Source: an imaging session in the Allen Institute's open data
# Three ways to be a VIP cell in one column of mouse visual cortex

VIP interneurons are usually described as one population that switches on when a mouse runs. In the patch of primary visual cortex recorded here, that description fits most cells but hides an arrangement by depth. A small group near the surface is active at rest and, on average, gains nothing from running. The main population around and beneath it surges when running begins, fades, and can be shut down by a very fast-moving pattern. Cells at about 250 µm and deeper keep going through both the long run and the fast pattern.

A second observation is more tentative. A strong, slow grating that usually suppressed the population excited it instead during spells of running that followed many minutes of strong gratings. All of this comes from one hour in one mouse.

## The circuit and the experiment

VIP cells are inhibitory neurons named for the vasoactive intestinal peptide they make. Other work has shown that they mainly inhibit somatostatin (SST) interneurons, which in turn inhibit the excitatory pyramidal cells (Pfeffer and colleagues, 2013). Active VIP cells therefore tend to release a brake on the cortex. Running recruits them, partly through acetylcholine (Fu and colleagues, 2014). SST cells inhibit them in return, and the two types divide up contrast: VIP cells respond to faint patterns and SST cells to strong ones (Millman and colleagues, 2020). Only VIP cells were recorded here, so every statement below about their partners is an inference.

A six-month-old male mouse, whose VIP cells made the calcium indicator GCaMP6f, was head-fixed on a disc and free to run. It had no task. Eight planes, each 400 µm across, were imaged 9.5 times a second. They yielded 98 distinct cell bodies with a clear signal, at depths from 68 to 330 µm. Silent or dim cells will have been missed, especially at depth.

Striped gratings drifted in one of eight directions for two seconds, with one second of grey between them. In two 14-minute contrast blocks, they drifted at one cycle per second (1 Hz) and ranged from 5 to 80% contrast. In two speed blocks, they stayed at 80% contrast and ranged from 1 to 15 Hz. The blocks alternated, with six minutes of plain grey at the midpoint.

Activity is given as the percentage change in fluorescence (ΔF/F), which a large background signal probably makes an underestimate, or in units of each cell's own standard deviation (SD). A "response" is the change from the half second before a grating. Shaded bands and error bars in the figures are standard errors across trials or running bouts.

## 1. Running lifts the population, and a stream of gratings holds it down

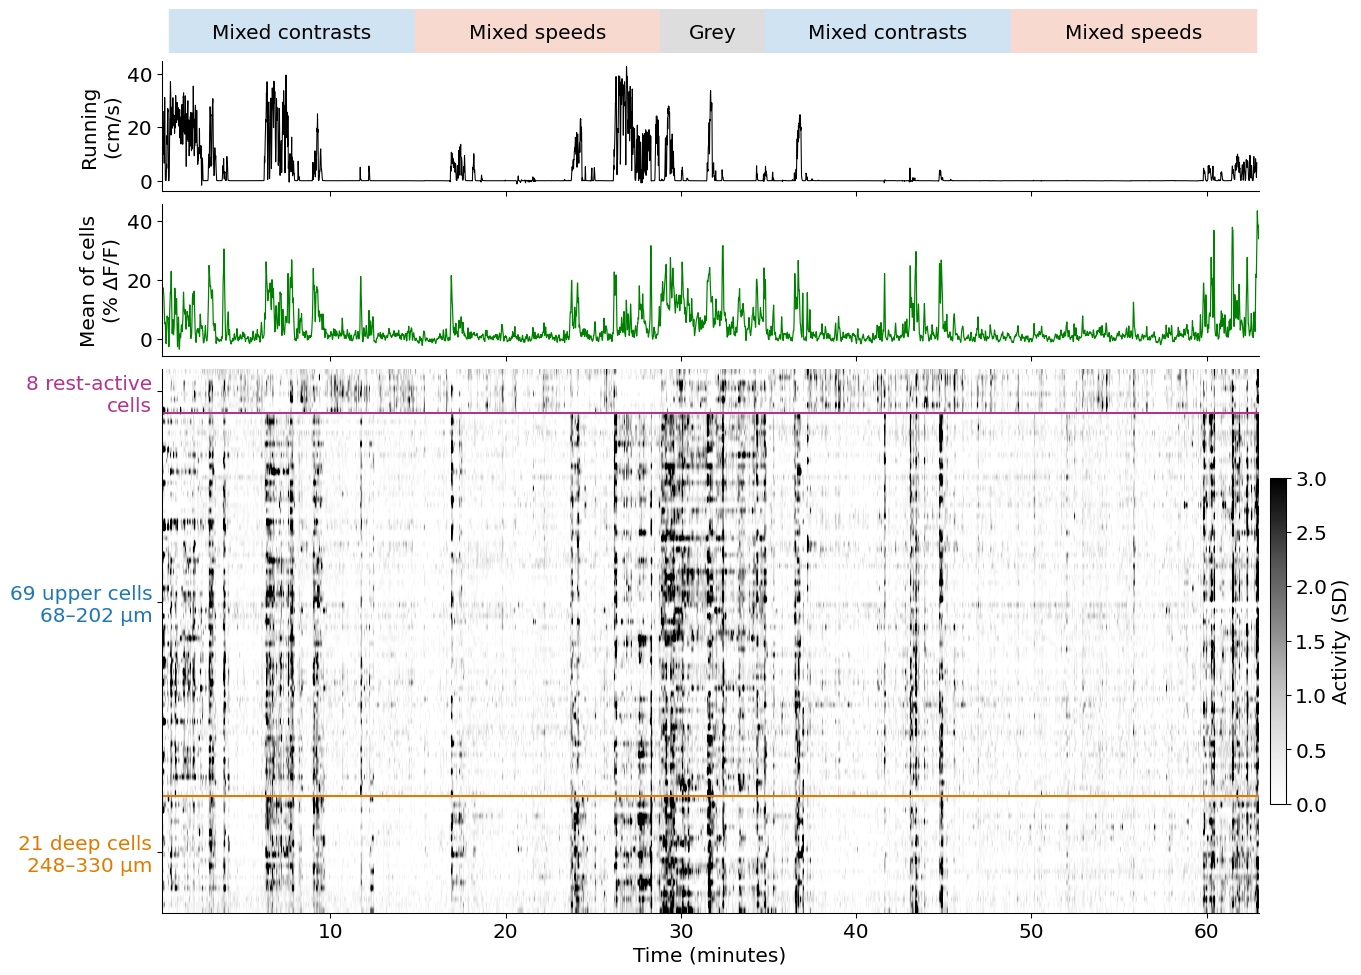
The mouse ran, meaning faster than 1 cm/s, for 19% of the session. During the grating blocks, running raised mean VIP activity from 1.1% to 8.6% ΔF/F, and 86 of the 98 cells were significantly activated. Speed hardly mattered. Activity stayed between 8.3% and 9.1% from a shuffle of 1–3 cm/s to a run above 20 cm/s. These cells seem to report the state that accompanies movement. The signal belonged to the cell bodies, which brightened more than ten times as much as the tissue around them.

Removing the gratings did nearly as much as running. On the plain grey screen, with the mouse still, activity averaged 6.6%, and 88 cells exceeded their resting level during gratings. Activity began near 12%, settled at about 6% by the third minute, and fell to about 1% in the minute after the gratings returned. Running on grey gave the highest level of the four conditions, 17%.

The near silence of VIP cells in a resting mouse is thus probably imposed in large part by the stimulus stream, through visually driven inhibition that one-second gaps are too short to clear. There was only one long grey period, however, and no pupil measurement, so greater alertness may have contributed.

## 2. Eight cells near the surface are active at rest

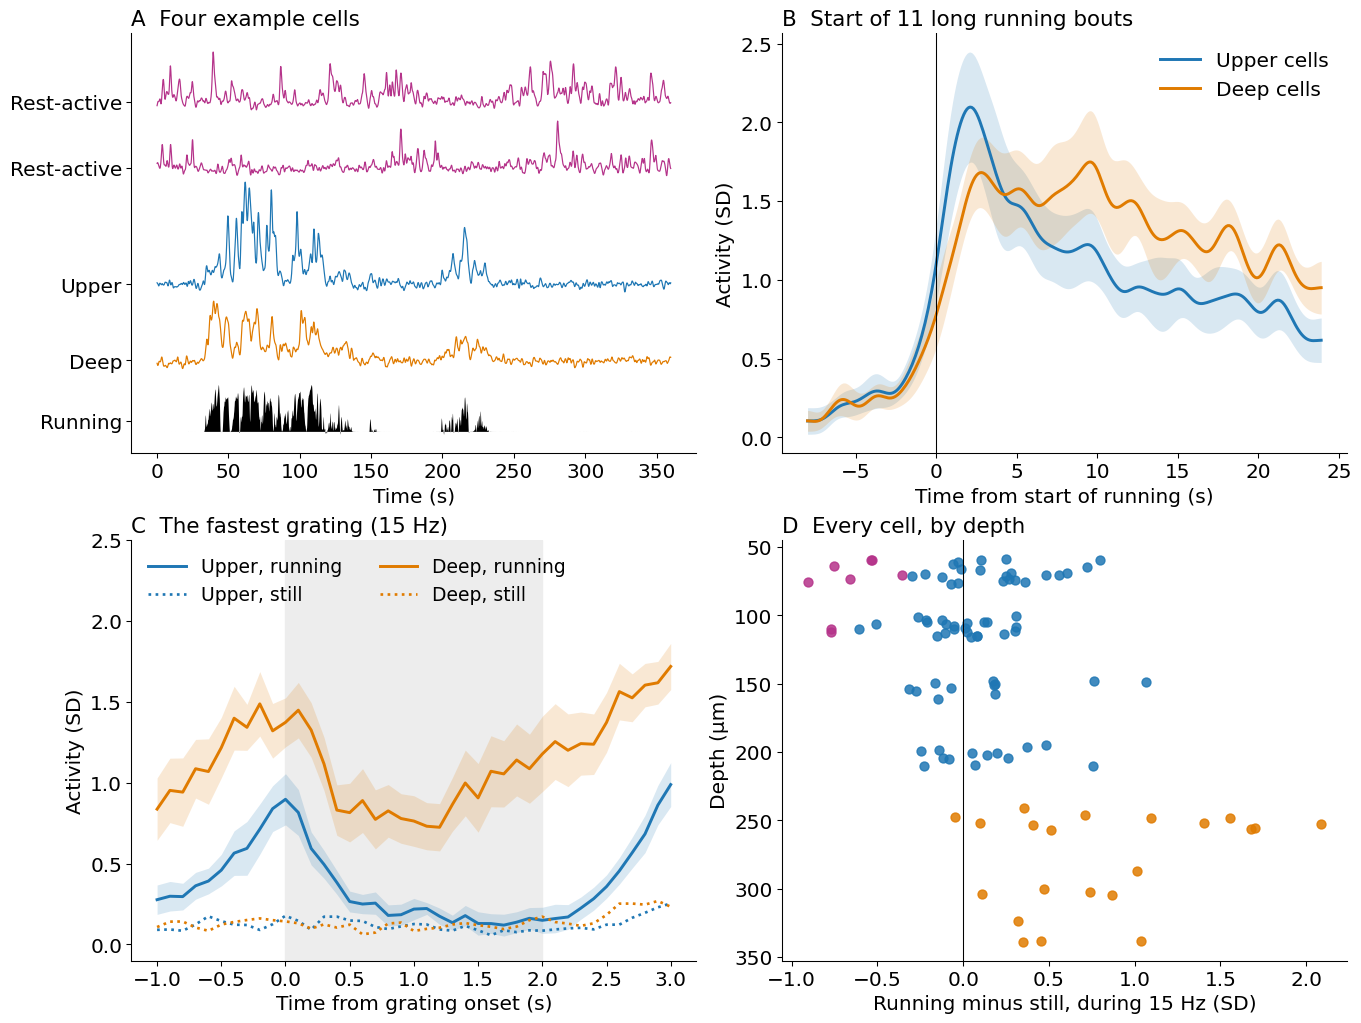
Eight cells broke the rule (panel A). They averaged 4.0% ΔF/F at rest and 2.1% during running, whereas the other 90 went from 0.9% to 9.1%. All eight lay in the two shallowest planes, at 68 and 108 µm, where they made up 15% of the 53 cells. None of the 45 cells further down behaved this way. One of the eight, small and faint, lies directly above another and may be its dendrite.

The trait lasted. The first half of the session alone singled out the same eight. In the second half, running changed their activity by −0.03 SD on average, with three above zero, against +1.07 SD in the rest. Only two were individually suppressed to a significant degree, so the safe description is that running fails to recruit them.

They also acted as a group. In the resting mouse, their trial-to-trial fluctuations correlated at 0.43 with one another, but at only 0.16 with other cells in the same planes. They were typically about 150 µm apart, too far for one cell's light spilling onto its neighbours to explain the coupling, which was just as strong between planes. At rest they carried a much larger visual signal than the cells around them: a median response to faint gratings of 1.6%, against 0.35%.

There is a candidate for their identity. Bugeon and colleagues (2022) matched activity to gene expression in visual cortex and found that VIP cells were more active during running, with one exception. The Vip-Reln type, thought to be the VIP cell of layer 1, did the opposite. The eight cells fit that type in position and behaviour, though most cells at the same depths were ordinary running-activated ones and no genes were examined here. If they too inhibit other interneurons, the top of the cortex has a source of disinhibition that works while the main VIP population is quiet.

## 3. Upper cells mark the start of a run, and deep cells stay on

The remaining cells differed by depth. The 69 upper cells, from 68 to 202 µm, peaked about two seconds after the mouse set off (panel B). By 12–22 seconds into a long bout, brief pauses included, they retained only 42% of their initial rise, even though the mouse had doubled its speed from 6 to 12 cm/s. The 21 deep cells, from 248 to 330 µm, rose less sharply and retained 86%. They faded proportionally less than the upper cells in 9 of 11 long bouts.

Fast gratings separated the two groups further (panels C and D). Under faint gratings, running added the same amount to both, about 1.1 SD. Under the 15 Hz grating it added just 0.10 SD to upper cells, which sank almost to their resting level within half a second. Deep cells dipped too, but they started higher, kept 0.81 SD of running-related activity, and began to recover while the grating was still on. Running significantly activated 15 of the 21 deep cells during this grating, against 11 of the 69 upper cells. The gap was narrower at 4–8 Hz, 0.44 against 0.76 SD, and absent under the strong, slow grating of the contrast blocks, which held both groups to about 0.4 SD.

The 15 Hz comparison rests on 22 running trials. The depth boundary was drawn after seeing the data, and it coincides with the division between the microscope's two scanning beams. The difference did appear separately in both speed blocks. Movement of the brain is an unlikely cause, because the gap depended on which grating was showing. So is stray screen light, because patches without a clear cell signal in the same deep planes changed by about 0.1% ΔF/F, against 6.8% in the deep cells.

One plausible mechanism is that upper cells receive a brief arousal signal together with strong inhibition from fast patterns, while deep cells receive a steadier drive or less of that inhibition. The groups overlap and may be two ends of a gradient. In either case, a mouse running through a fast-moving scene could have its VIP cells largely off in the upper cortex and still on a little further down.

## 4. VIP cells favour faint motion along one axis

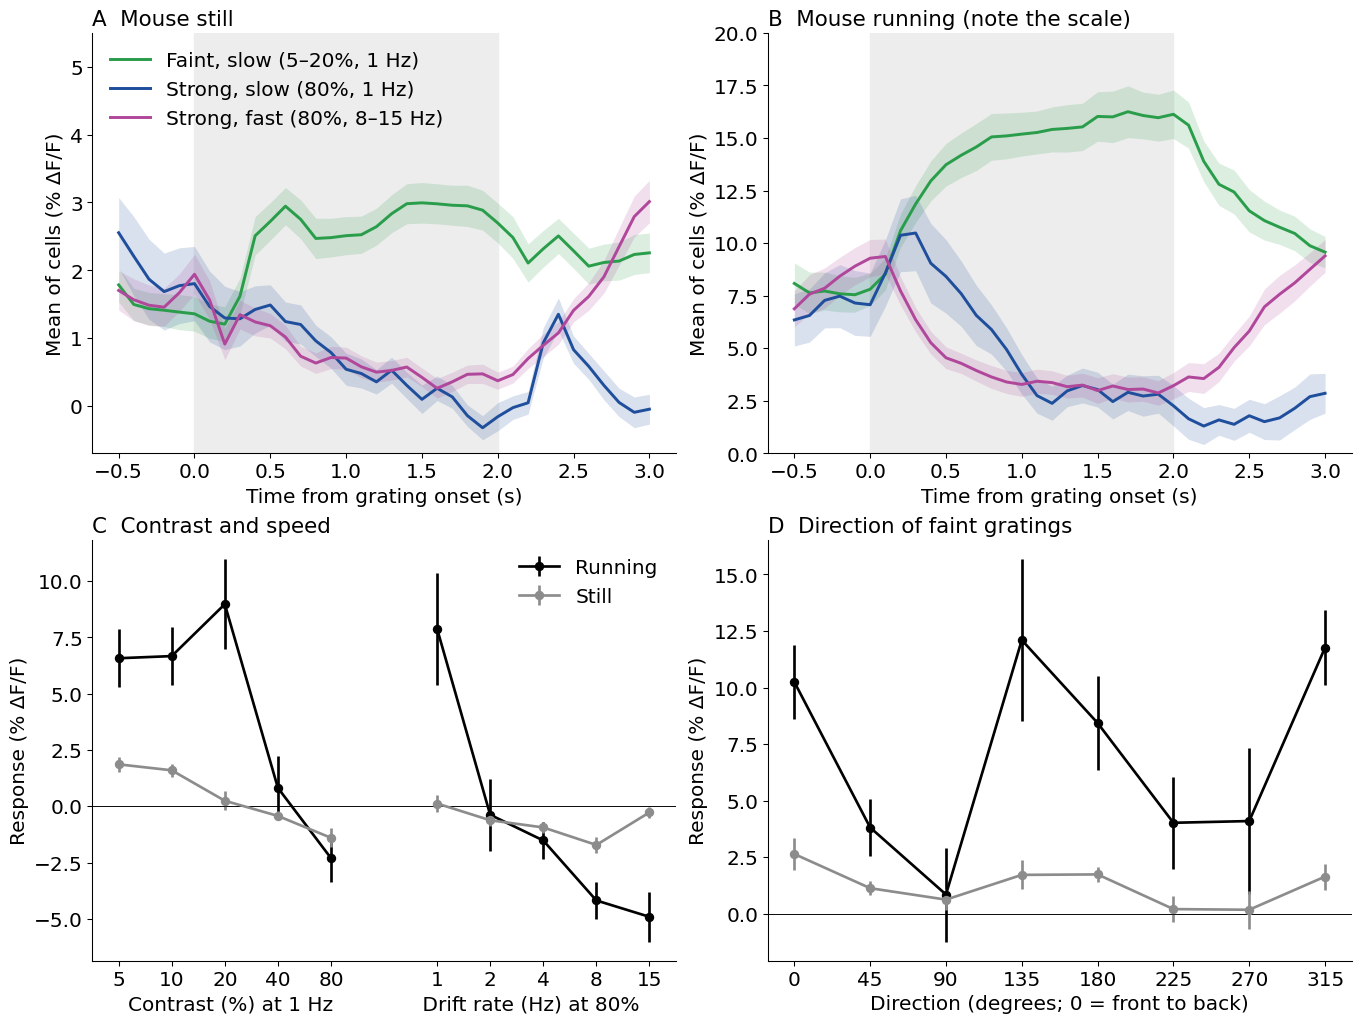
The known preference for low contrast was nearly universal (panels A to C). Contrast significantly affected 86 cells, and 85 of them were most active at 20% or below. Running enlarged the response to faint gratings sixfold, from 1.2% to 7.3% ΔF/F. Both the contrast tuning and its amplification fit mutual inhibition with SST cells: strong patterns let the SST side win, and running tips the balance toward the VIP side.

Drift rate affected 85 cells. Of these, 79 were most active at 1 Hz, and 63 were least active at 8 Hz. The preference for slow drift, however, came from periods of movement, especially the episodes described in section 6. In the completely still mouse, the 49 cells sensitive to drift rate split about evenly between the extremes, with 22 most active at 1 Hz and 24 at 15 Hz. What persisted at rest was the trough at 8 Hz, shared by 39 of them.

At rest, the preference for faint gratings need not mean excitation. On 22 trials when the screen simply stayed grey, activity rose by 2.3%, at least as much as with a faint grating. In the still mouse, much of the apparent response may be recovery from the previous stimulus, which a faint grating fails to interrupt.

Direction partly matched the published picture (panel D). Millman and colleagues found VIP cells overwhelmingly tuned to front-to-back motion, the direction in which the world flows past a running mouse. Here 41 cells were sensitive to the direction of faint gratings, and 25 of them did peak at front-to-back, assuming the screen was arranged as in that study. But the population responded almost as well to the reverse, 3.4% against 4.2%, and the difference was not significant. The clearer preference was for an axis tilted about 20 degrees from horizontal, a tilt that could partly reflect the angle of the eye to the screen. The four directions nearest that axis gave 3.7%, and the other four gave 1.1%. The bias appeared in both contrast blocks, and the mouse's running did not depend on direction. VIP cells may inherit it from the pyramidal cells they pool, in which case it could vary with position in the visual map.

## 5. Fast and slow gratings leave different aftermaths

The population rose sooner as faint gratings became stronger, reaching half its peak in 0.53 seconds at 5% contrast, 0.36 at 10% and 0.28 at 20%. No dependable order emerged from the noisier timings of single cells. Among 62 cells excited by 10–20% gratings, the middle half reached this point between 0.32 and 0.46 seconds, and a cell's rank on one set of trials did not predict its rank on another.

The end of a grating was more revealing (panels A and B). After a fast grating of 8–15 Hz, activity climbed from 1.1% to 4.2% within the one-second gap, taking rest and running together, and 68 cells rebounded significantly. After a slow, strong grating in the contrast blocks, the population was just as suppressed but stayed down, ending the gap at 0.5%. Slow gratings produced no rebound in the speed blocks either. In the still mouse, they instead triggered a brief flash of activity that peaked 0.4 seconds after they vanished. It appeared in 36 cells, including all eight rest-active cells but only one deep cell, and was absent from the population average during running.

VIP cells are known to ramp up between familiar images in trained mice, which could reflect anticipation of the next image (Garrett and colleagues, 2020). Here the ramp needed no task, and it depended on what had just been shown although the rhythm never changed. Release from inhibition explains that more simply than a clock does. One guess is that a slow grating leaves an afterimage that keeps the inhibitory circuit engaged, while a fast one averages to grey and leaves none.

## 6. A grating that usually suppresses VIP cells can also excite them

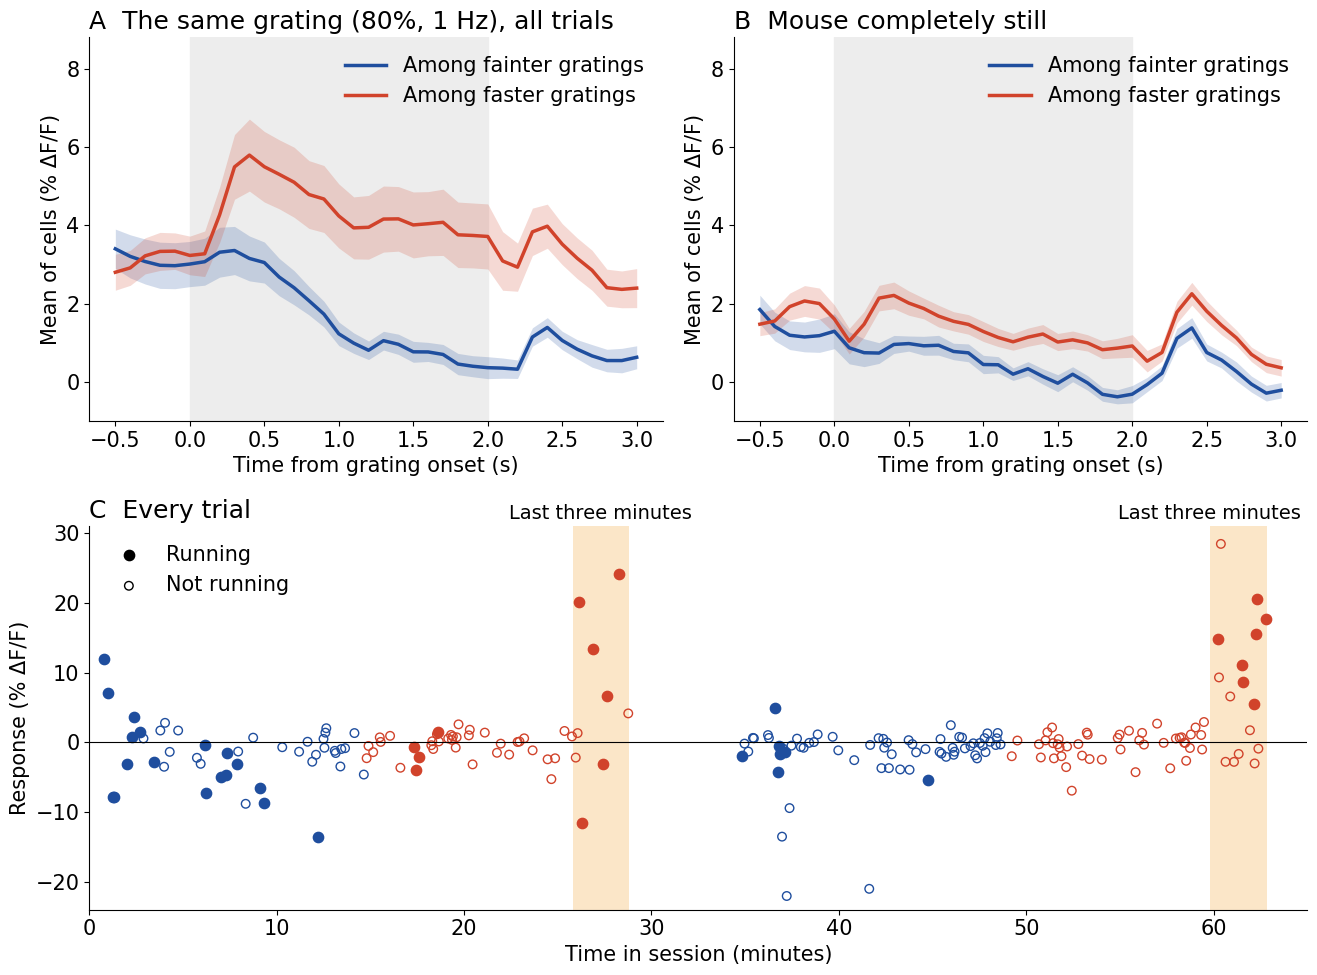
The 80%, 1 Hz grating occurred in both kinds of block. In the contrast blocks it was the strongest pattern on offer, and in the speed blocks it was the slowest. On average the population started from the same level in both, 3.1% ΔF/F, and then diverged (panel A). Among fainter gratings it fell by 1.6% (112 trials). Among faster gratings it rose by 1.3% (109 trials). With running, direction, starting level and elapsed time taken into account, the difference was 2.5 ± 0.6% ΔF/F.

The excitation, however, belongs to two episodes (panel C). In the last three minutes of each speed block, the mouse was running on and off, and the grating raised activity by an average of 7.3% (25 trials), on some trials by more than 20%. On the other 84 trials it lowered activity by 0.4%, equally in both speed blocks. Across all trials, 74 cells responded significantly more positively in the speed blocks and none did the opposite, but fewer than ten remained significant without those six minutes.

When the mouse was completely still, the grating mildly suppressed the cells in both contexts, by 1.0% among fainter gratings and 0.4% among faster ones (panel B). From a matched starting level the difference was 0.7 ± 0.2%. A similar gap remained after the grating had gone, so it may be a small shift in background activity more than a change in the response.

Running alone did not bring excitation either. In the contrast blocks, the grating lowered activity in the running mouse by 2.3%, against a rise of about 8% during running in the speed blocks. But there were only 42 such trials, bunched early in the contrast blocks and late in the speed blocks, and the difference was not significant once elapsed time, direction and starting level were allowed for.

One guess is that adaptation and arousal act together. Heintz and colleagues (2022) found that over several seconds of high contrast most SST cells respond less and less, while VIP cells respond more and more. If a similar process builds over minutes, uniformly strong gratings could weaken the inhibitory pathway until, in an aroused mouse, a slow, strong grating acts like a faint one. With only two episodes, an unusual state of arousal could also explain the excitation by itself.

## 7. The shared preference is stable, and individual preferences are slight

The two contrast blocks began 34 minutes apart, and 93 of the 98 cells favoured faint over strong gratings in both. Finer preferences held up much less well. Only 35 cells kept the same best contrast, where 25 would be expected from pairing cells at random. A cell's contrast tuning in the first block predicted its own later tuning with a median correlation of 0.76, but predicted another cell's almost as well, at 0.68.

Direction tuning was noisier but more individual, with a correlation of 0.41 within a cell and 0.17 between cells. Interleaved trials agreed about as well as the separated blocks did, 0.82 for contrast and 0.36 for direction. Most of the apparent change is therefore trial-to-trial variability, with little sign of drifting preferences. This is what would be expected of cells that pool many of the same local inputs.

## What this column suggests

The VIP cells in this column largely agreed about the visual scene: they were most active when it was blank or faint. They differed more in how they combined that message with behaviour. A few superficial cells carried it at rest, the upper majority carried it most strongly at the start of movement, and deep cells stayed active through sustained running. If each group disinhibits the cortex near it, then the depth at which the brake is lifted shifts as a mouse rests, sets off and keeps running. Testing that guess will take more animals, molecular identification of the cells, and recordings from their SST and pyramidal partners.

